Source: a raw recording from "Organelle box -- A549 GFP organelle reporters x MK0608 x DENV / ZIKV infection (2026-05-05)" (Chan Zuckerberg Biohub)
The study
Live human A549 lung adenocarcinoma cells carrying one GFP organelle marker and one mCherry virus reporter are filmed with or without dengue or Zika virus, in MK-0608 (an inhibitor of viral genome replication) or its solvent DMSO.

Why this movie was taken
It is one of 16 fields of well B3, uninfected cells in 30 µM MK-0608; well B2 is uninfected with DMSO. Fields may overlap and are not independent replicates. Top left: GFP-SEC61B (endoplasmic reticulum). Top right: label-free phase, one plane. Bottom left: mCherry pAL40, a dengue infection sensor; from general knowledge, such sensors are anchored in the endoplasmic reticulum and move to the nucleus when cut by the viral protease. Bottom right: merge, GFP green, mCherry magenta. Spinning-disk confocal, 0.353 µm per pixel; four frames at 0, 6, 12 and 18 h after the first, so events between frames are unseen. GFP is a maximum projection that may not span the cells' whole depth. Fluorescence is reduced in size, with gamma 0.7 and fixed contrast; the brightest parts can saturate. Bleaching, drift and focus are uncorrected.

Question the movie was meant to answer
Without virus and with the drug, what do the endoplasmic reticulum marker, the sensor's distribution and the cells' shape and number do over 18 h?

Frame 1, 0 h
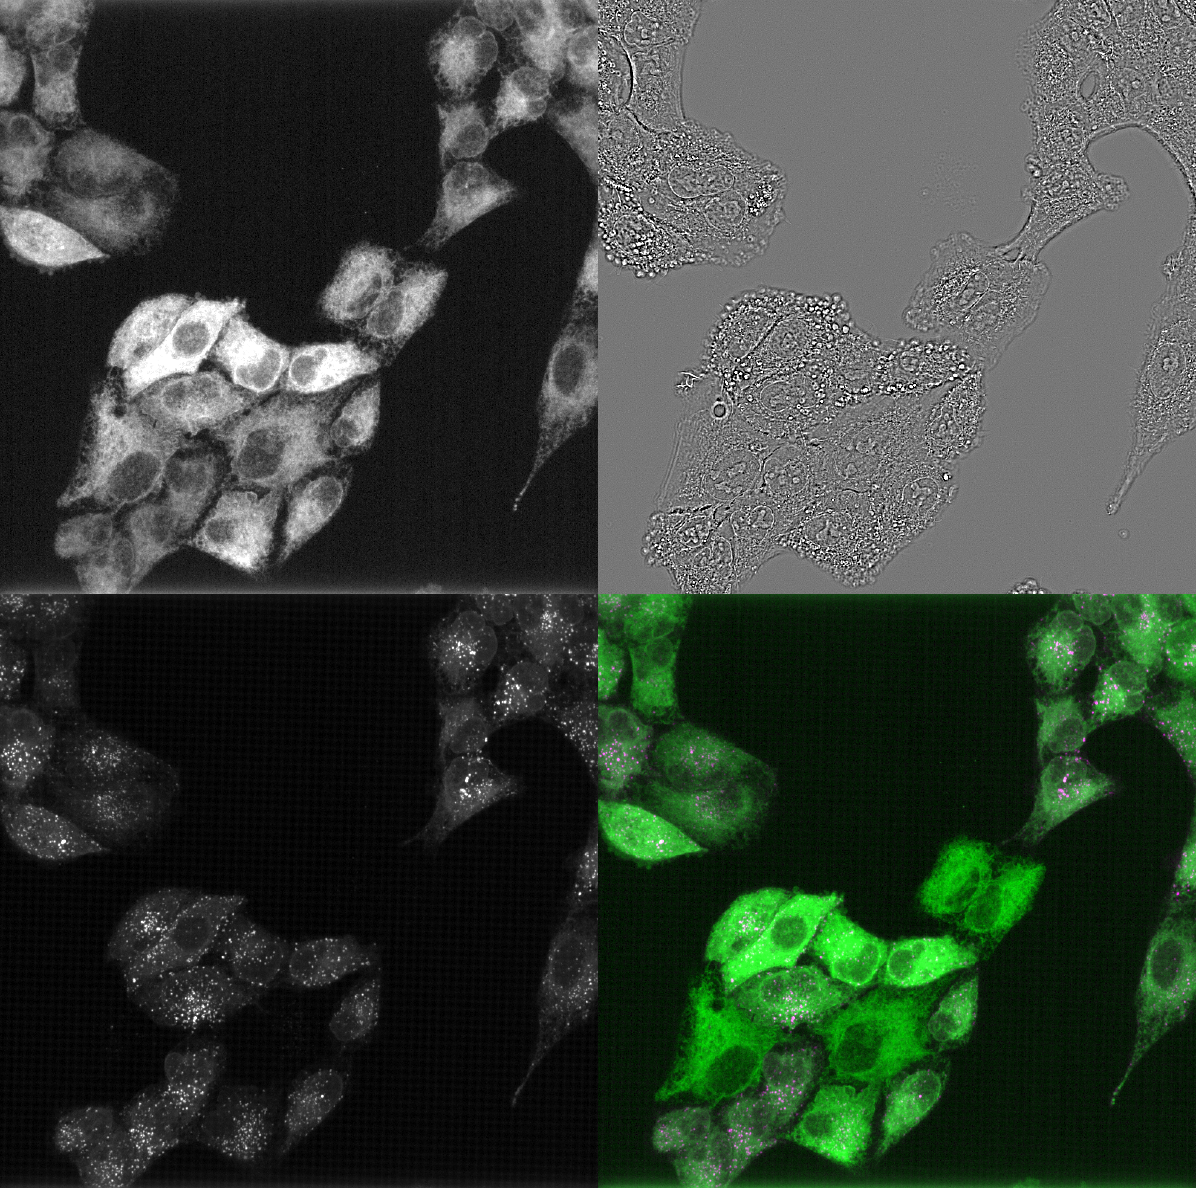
These A549 cells are an uninfected control, asking what MK-0608 alone does to the endoplasmic reticulum (ER), the sensor and growth. SEC61B is a tail-anchored subunit of the ER translocon, the channel through which new secretory and membrane proteins enter the ER. Dengue and Zika remodel this membrane to replicate. MK-0608 is a nucleoside analogue that, once phosphorylated, stops the viral polymerase; without virus, only off-target effects on the host should appear. With no viral protease, the sensor should stay uncut and out of the nucleus, as a similar ER-anchored reporter does in mock-infected cells (PMC9640912).

At the start the cells look healthy, spread in cohesive epithelial islands with thin margins, nucleoli and open space to grow into. SEC61B fills the cytoplasm as a dense, fine meshwork, thinning toward the edges and outlining nuclear envelopes around darker nuclei, as expected of intact ER. Its level varies severalfold between neighbours, probably reflecting transgene expression. Several nuclei are already lobed or accompanied by small SEC61B-rimmed compartments, probably micronuclei, so this irregularity predates the filming.

The sensor gives weak cytoplasmic and nuclear-rim signal plus bright, often juxtanuclear puncta, possibly mCherry persisting in lysosomes, where it resists acid and proteases (PMC3931630), or aggregates. Nuclei of expressing cells carry a haze at roughly half the cytoplasmic level, a baseline to set against later frames. Several SEC61B-positive cells, including the pair bridging two islands, show almost no sensor and could not report cleavage.

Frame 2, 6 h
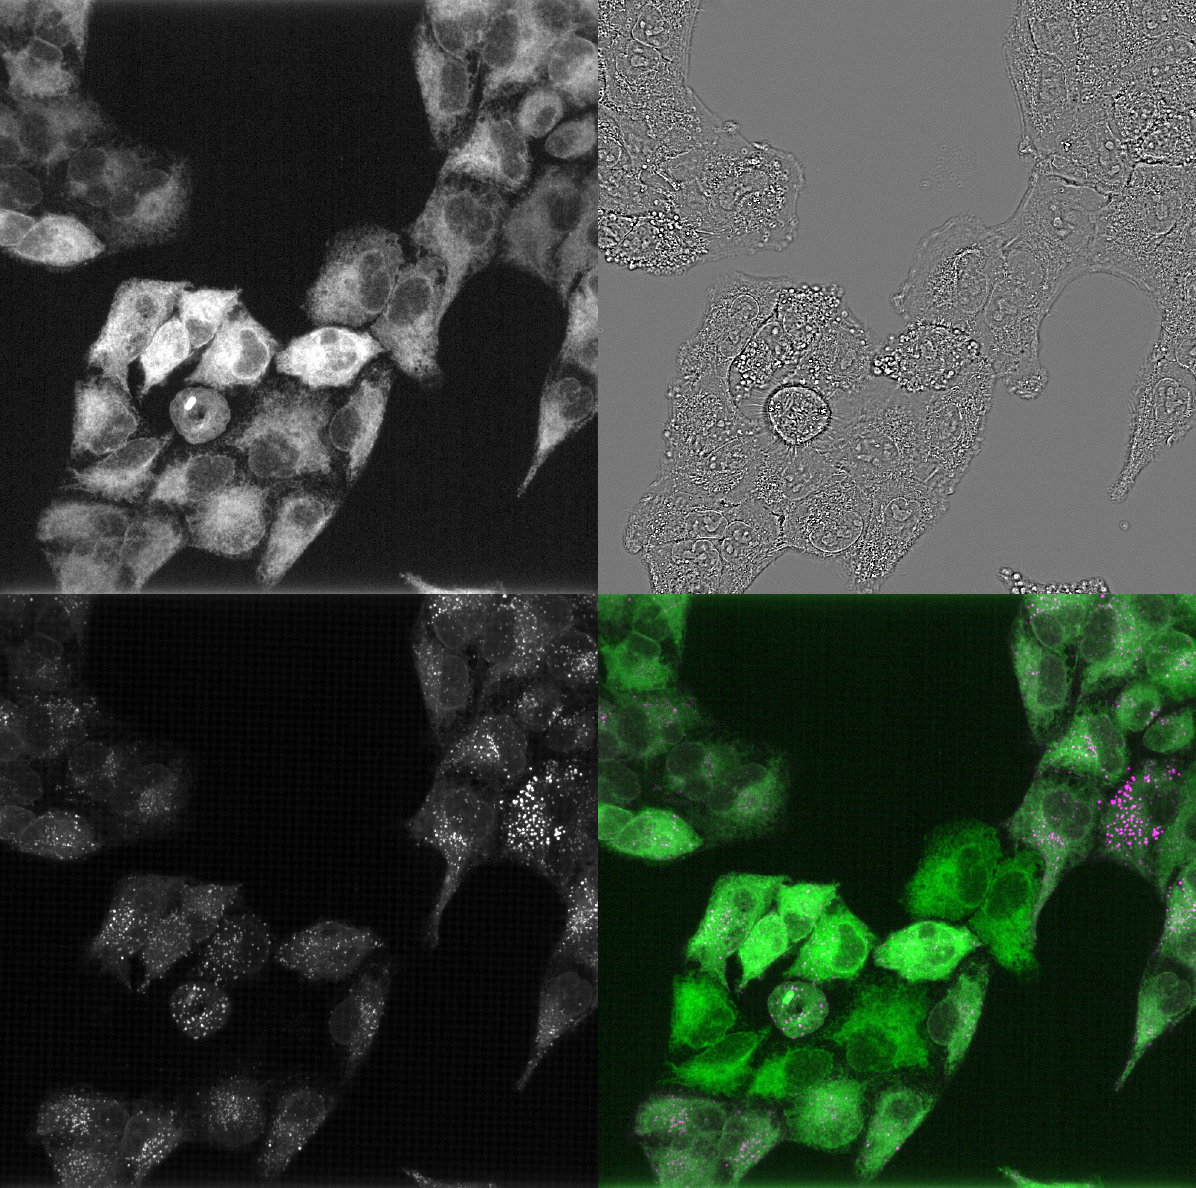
The population is growing, dividing and migrating under the drug. In the large island a cell has rounded up, anchored by radiating retraction fibres, apparently in mitosis. Its ER has lost the usual nuclear outline and forms a ring around a dark centre, probably condensed chromosomes excluding membrane. The bright SEC61B patch beside it could be clustered ER. A dying cell can also round up, but the fibres and smooth outline favour mitosis. It sits where a puncta-rich cell with a two-lobed nucleus was, and its puncta are now scattered, probably because the interphase organelle arrangement has dispersed.

Other cells have probably already divided. Just above it, two compact, refractile cells with equally strong SEC61B occupy the place of one very bright cell. The island's sensor-poor cells now number four where there were two, each smaller than before, as expected of daughters sharing low expression. The cell bridge has widened as cells spread and crawled together, and cells now cover about 52% of the field, up from 43%.

Interphase ER remains a continuous meshwork, and the sensor stays dimmer over nuclei than in the cytoplasm. One cell in the neighbouring island carries far brighter puncta; accumulation or arrival from outside the field could explain this, but it is not nuclear translocation.

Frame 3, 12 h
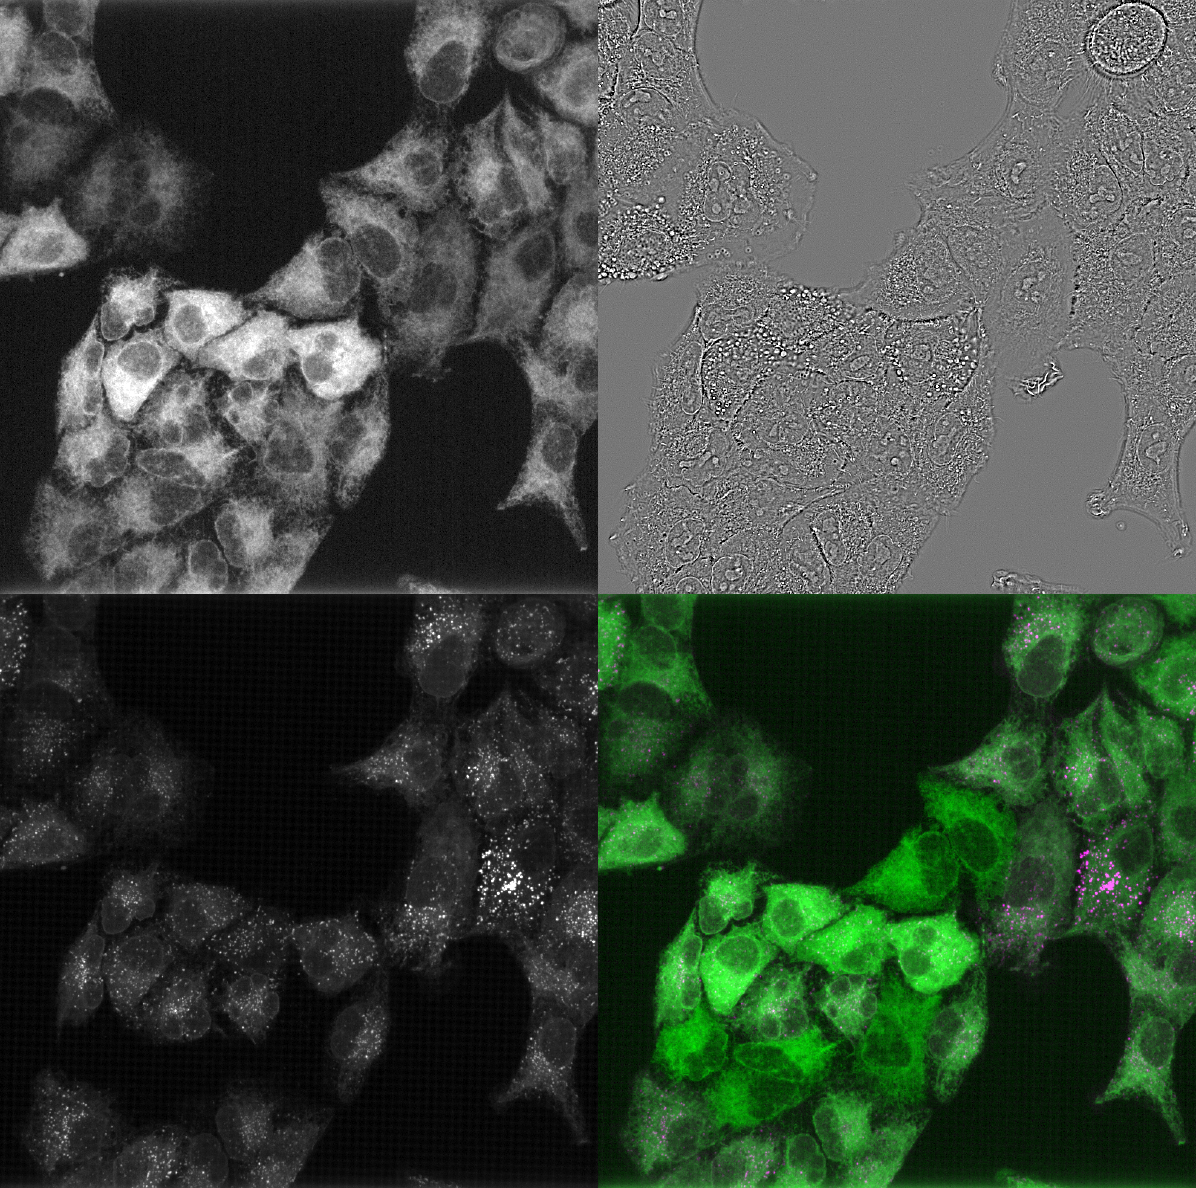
The rounded cell of 6 h has probably completed division. In its place lie two spread neighbours with similar intermediate SEC61B and sensor puncta, set among sensor-poor cells, which fits daughters that inherited both the ER and the puncta. Their SEC61B again outlines nuclei and the bright patch is gone, so that patch was transient. Each daughter contains several SEC61B-free compartments, some also rimmed by sensor, probably lobed nuclei or micronuclei from imperfect chromosome segregation, though vacuoles are possible. Their presumed mother already had a two-lobed nucleus at 0 h, so the irregularity was probably inherited at least in part and cannot be pinned on the drug.

The two compact, bright cells of 6 h have spread and each shows a smooth nucleus, which supports their being healthy new daughters. Another cell, in the neighbouring island, has rounded up on retraction fibres, probably entering mitosis, so cells still appear to cycle under MK-0608. The sensor-poor bridging pair has crawled and spread, the two islands now meet over a broader front, and cells cover about 63% of the field.

The interphase ER remains a fine meshwork. In the puncta-rich cell, sensor has gathered into a cluster beside a still-dark nucleus, perhaps by lysosomal clustering, with no sign of cleavage.

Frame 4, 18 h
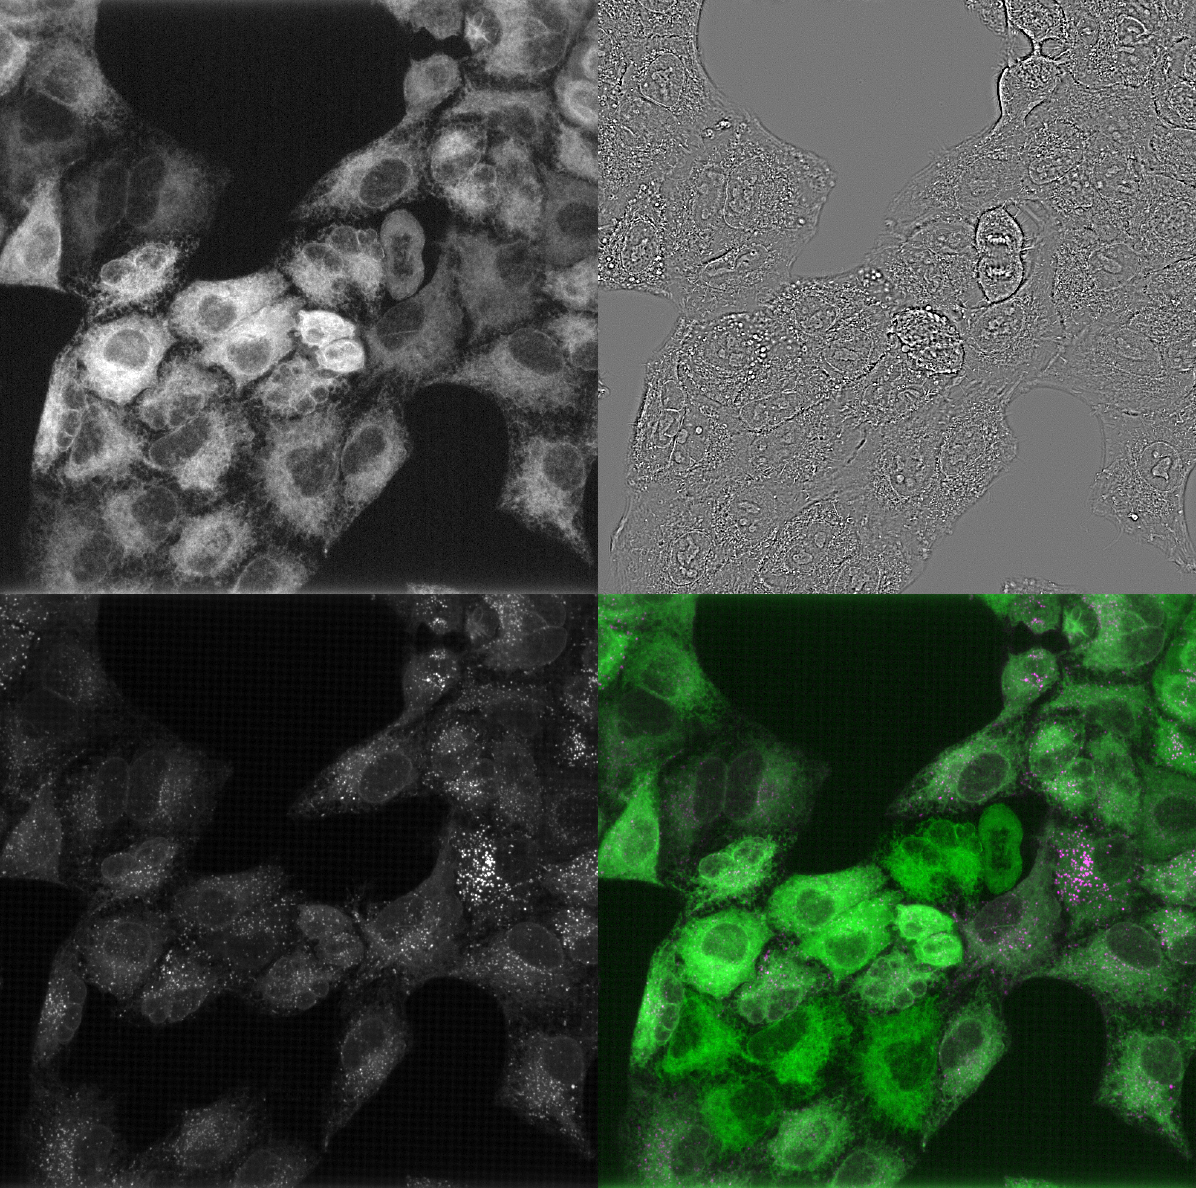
Cell division is directly visible now, so MK-0608 has not blocked the cycle here. One sensor-poor cell, probably from the bridging pair, is in late anaphase or early cytokinesis: two chromosome plates lie on either side of a cleavage furrow, and SEC61B-labelled ER is kept outside the spindle and chromosomes, the usual membrane exclusion zone of human mitosis (PMC9066052). Two small, compact cells with equally strong SEC61B have replaced a bright cell nearby. They are probably new daughters, since a similar refractile pair at 6 h went on to spread. At the island margin, two cells joined by a narrow bridge, with sensor puncta facing each other across it, are probably finishing cytokinesis. The fate of the cell rounded at 12 h is unclear.

Not every division may be clean. Beside the anaphase cell lies sensor-poor material with several nuclear-like compartments; its ER forms two bodies, so it could be one cell after faulty segregation or slippage, or two daughters of the bridging partner. Similar clusters elsewhere are rimmed by SEC61B and, where expressed, sensor, favouring lobed or micronucleated nuclei over vacuoles. Such nuclei are also common in vehicle-treated cells, so the drug is not needed to produce them.

Migration and growth have joined the islands further, with about 71% of the field covered. Interphase ER stays reticular, and the sensor remains largely cytoplasmic, still clustered beside the puncta-rich cell's dark nucleus.

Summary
SEC61B marks the ER, which fills each cell and wraps its nucleus. The sensor should leave that membrane only when viral protease cuts it. Without virus, MK-0608 has no polymerase to block, so these cells reveal its host effects. From 0 to 18 h the interphase ER stayed a continuous meshwork with nuclear rims, and the sensor stayed mostly cytoplasmic and punctate. The cells kept cycling: several, including one with very strong SEC61B, had probably divided by 6 h; one rounded at 6 h was probably replaced by two puncta-bearing daughters by 12 h; another was rounded at 12 h; and at 18 h one was in anaphase while a bridged pair was probably finishing cytokinesis. In the anaphase cell the ER was excluded from the segregating chromosomes, as expected when mitosis reorganizes the nuclear envelope. Migration, spreading and probably proliferation joined the islands and raised the cell-covered area from about 43% to 71% of the field. Lobed or micronucleated nuclei were present from 0 h and conspicuous at 12 and 18 h.

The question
The movie answers this largely for one field. All four frames show reticular interphase ER. In sampled expressing cells the sensor over the nucleus stayed at roughly 0.5 to 0.7 of the cytoplasmic level with no upward trend, and vehicle-treated cells gave similar values, so there is no sign of cleavage. That haze, and cells with almost no sensor, limit what a threshold could score. Median SEC61B brightness in cells fell modestly; cell spreading or bleaching could explain this, and vehicle fields also dimmed slightly. Cells remained spread and adherent apart from rounded, dividing or compact ones, and no widespread death is visible. Covered area also rose in the vehicle fields examined, but cells crossed the field edges and fields of one well are not independent, so small drug effects on cycling, nuclei or ER cannot be excluded.

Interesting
Multi-compartment nuclei appear in the 6 h mitotic cell's presumed daughters, whose mother was already two-lobed at 0 h, and beside the anaphase cell at 18 h. Similar nuclei are common in vehicle-treated cells, which argues for a trait of this cell line or its handling rather than a drug effect. I am fairly confident they are nuclear, but not of the cause; faulty segregation is plausible. A DNA and lamin stain, histone imaging every few minutes, and blind scoring against DMSO would test it.

One cell, probably the same from 6 to 18 h, carries exceptionally bright sensor puncta that gather beside its dark nucleus. A giant vehicle-treated cell shows the same, so the drug is not required. Lysosomal accumulation is plausible, since mCherry persists in lysosomes (PMC3931630), as is aggregation. LAMP1 staining and lysosomal inhibition could distinguish them.

Several cells with strong SEC61B are packed with refractile granules, most clearly at 0 to 12 h, and a bright vehicle-treated cell is too. These could be lipid droplets or vesicles linked to ER load, or compact, thick cells could simply project more signal. The association is suggestive only. Lipid and lysosome dyes, with full-depth SEC61B measured per volume, would test it.

